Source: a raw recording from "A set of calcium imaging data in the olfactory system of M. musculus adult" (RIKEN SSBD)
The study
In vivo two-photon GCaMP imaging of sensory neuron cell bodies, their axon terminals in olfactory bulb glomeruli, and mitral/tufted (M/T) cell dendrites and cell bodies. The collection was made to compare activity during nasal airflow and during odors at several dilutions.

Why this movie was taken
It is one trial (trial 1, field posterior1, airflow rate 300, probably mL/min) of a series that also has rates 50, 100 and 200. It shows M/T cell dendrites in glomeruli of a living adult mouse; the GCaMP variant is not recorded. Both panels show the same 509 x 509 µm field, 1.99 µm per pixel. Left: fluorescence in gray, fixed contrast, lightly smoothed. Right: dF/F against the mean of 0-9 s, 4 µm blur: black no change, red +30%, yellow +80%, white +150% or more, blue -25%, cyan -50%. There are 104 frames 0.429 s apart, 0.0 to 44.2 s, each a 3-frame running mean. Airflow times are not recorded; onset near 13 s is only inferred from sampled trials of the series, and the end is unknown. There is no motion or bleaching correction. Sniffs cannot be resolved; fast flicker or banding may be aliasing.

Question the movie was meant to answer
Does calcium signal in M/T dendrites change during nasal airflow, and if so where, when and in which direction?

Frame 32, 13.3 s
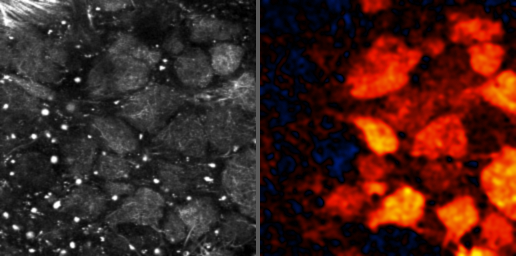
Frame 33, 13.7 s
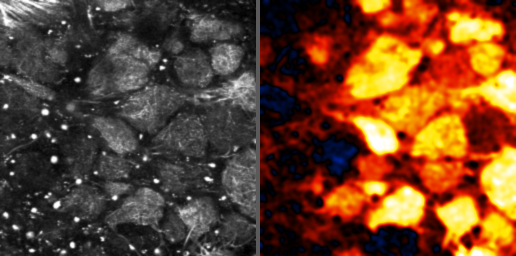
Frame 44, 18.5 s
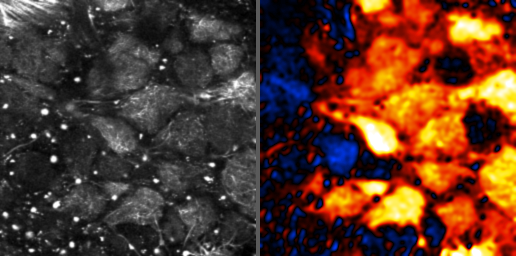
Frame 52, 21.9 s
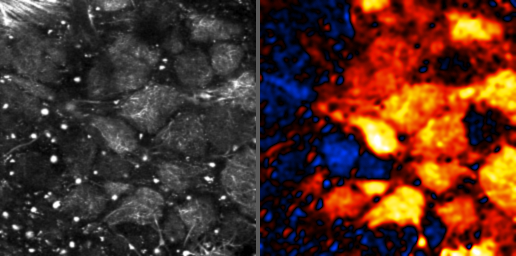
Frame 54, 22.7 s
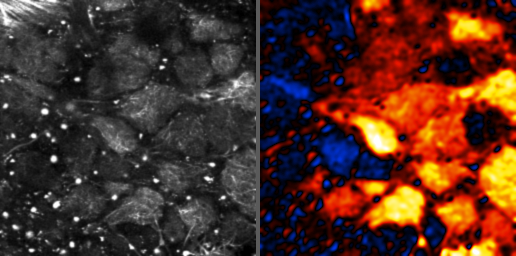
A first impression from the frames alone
The same glomerulus starts late and stops late, as if its input were low-pass filtered. Seen: at 13.3 s it is barely raised and at 13.7 s still well below its neighbours, yet by 15.0 s it is strongly bright. At the decline it barely changes for several frames and holds near 50% at 30.5 s. The running mean blurs all domains alike, so it cannot delay one alone. Raster timing is also unlikely, since tufts in rows above and below respond earlier. Inferred: slow-on and slow-off kinetics in one unit could mean a sorbing trace odorant, a slow sensory receptor class, or self-sustaining external tufted cells, rather than direct mechanical drive with quick kinetics.

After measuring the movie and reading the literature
One odor-map unit stays active after airflow stops
In four of six trials, all at the stronger airflow settings, one small unit of a mouse's smell map stayed active about ten seconds after most neighbours went quiet, but it started only a fraction of a second late, so one slow filter cannot explain both.

The cause of this signal could not be tested: there is no terminal imaging, filtered-air control, breathing trace or unsmoothed raw data, and rates 200, 100 and 50 have one trial each.

What is seen is a wedge glomerulus that stays bright after most of the field goes dark, in 4 of 6 trials. In the three rate-300 trials and the one at 200 its tail at 27-30 s is 0.59-0.87 dF/F, the largest of 14 responding regions each time, and it falls to half at 32-33 s while fast neighbours do so by about 24 s. The tail is 0.02 at rate 100 and 0.28 at rate 50. Three other glomeruli (F, M, L) also outlast the decline, so it is the extreme of a group. The tail keeps the wedge's outline, nearby gaps barely change and drift is under half a pixel. The 3-frame running mean spans about 1.3 s and cannot make a tail of about 10 s.

The late start is real but slight. With the running mean undone and scan row corrected, the wedge rises 0.08-0.22 s after lower-row fast peers in 6 of 6 movies. That is about half a frame or less, relies on reconstructing smoothed data, and the wedge is latest of all regions in only 2 of 6; with M among the peers the lag is 0.03 s at rate 50.

The two features do not make one low-pass filter. Against peer I the onset needs about 0.5 s and the offset 13-20 s; one constant describes the full response badly in three tail movies (R2 0.02-0.23) and partly in the fourth (0.54). The lag occurs without a tail at rate 100, and F has a tail without a lag. Delay and tail are uncorrelated in 6 of 6 movies, though 14 points give little power.

The better description is a fast adapting response plus a long-lasting component. A sharp rate switch is not shown: a fixed slow branch driven by briefer neighbours' activity already predicts smaller tails at low rates (0.15-0.25 with I, K or N), against 0.02 and 0.28 observed. The late plateau fluctuates as a unit, above baseline variation, which hints at renewed activity, but aliased breathing is possible.

Trace odorant and self-sustaining glomerular excitation remain about equally likely. The likely source paper could not be read. The nearest paper opened, PMC8059884, already describes prolonged glomerulus-specific input after odor offset and latency spread of this size. What is left is a repeatable airflow example in one field.

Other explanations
1. Single low-pass stage (first reader's wording): under 5%. For: W is both latest and longest in 2 of 6 movies. Against: a roughly 20-50-fold gap between onset and offset time constants against I; lag without tail (100_2); tail without lag (F).

2. Fast branch plus a fixed slow branch in parallel (e.g. slow receptor class or clearance): about 30% as a description of the tail's form. For: own fits R2 0.71-0.88 with I in the 4 tail movies. Against: fitted slow tau runs to the 60 s limit in some trials; 300_1 parameters overpredict 100_2 and underpredict 50_4 and the other 300 trials; bumps are not captured.

3. Sorbing trace odorant: about 40% as the cause. For: confined to few glomeruli, largest at high rates. Against: predicts smoother decay; 50_4 exceeds 100_2. Untested.

4. External tufted or mGluR persistence: about 35%. For: plateau, unit-wide bumps. Against: no presynaptic recording; slow aliasing of breathing could make bumps.

5. Post-airflow rebound: about 15% alone. For: O, P, H, D, Q rise 0.2-0.4 after 24-28 s; D and W rise together at 50. Against: W's tail at 200-300 is larger and continuous with its response.

6. Slow indicator in W: under 5%; at 100 W falls from 1.34 (14-16 s) to 0.31 (18-20 s).

7. Artefact: under 3% for the tail; about 15% for the onset lag.

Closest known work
Nearest: PMC8059884 (opened). Glutamate input to mouse M/T dendrites varies by glomerulus and includes 'prolonged increases that returned slowly to baseline after odorant offset'; median-subtracted OSN onset latencies -91 to +189 ms; dynamics change with concentration. Left as new: airflow without a named odor, M/T calcium, a tail of about 10 s or more, and lag and tail measured in one glomerulus over 6 trials.

PMC8578712 (opened): cites mGluRs as mediating prolonged odor-evoked M/T responses in vivo (Matsumoto 2009; Dong and Ennis) - cited work not opened. Odors, not airflow.

PMC3027679 (opened): airflow alone patterns rat M/T firing; flow rate affects odor sorption. No persistence in passages read.

PMC6768483 (opened): regional OSN timing and pressure responses. No such tail in passages read.

PMC12506969 (opened): airflow discrimination by mice. No such tail in passages read.

PMC6397951 (abstract only): glomerulus-specific onset latencies in juxtaglomerular cells.

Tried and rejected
Single low-pass of I, K or L: fails for the whole response in 300_1, 300_3 and 300_4 (R2 at most 0.32), and is partial in 200_3 (0.35-0.70). Two parallel filters: decent own fits but poor transfer to 100_2 and low tails elsewhere; not fully rejected. Onset delay against tail, 14 ROIs: no significant relation in 6 of 6. Bleed-through and motion: rejected. Shared post-offset fluctuations with other glomeruli: sign inconsistent between trials. Pixel latency maps show scan-row effects and trial-variable late groups (E, G, L), and put W at only the 65th-97th percentile of its rows, so fine ranks are fragile.

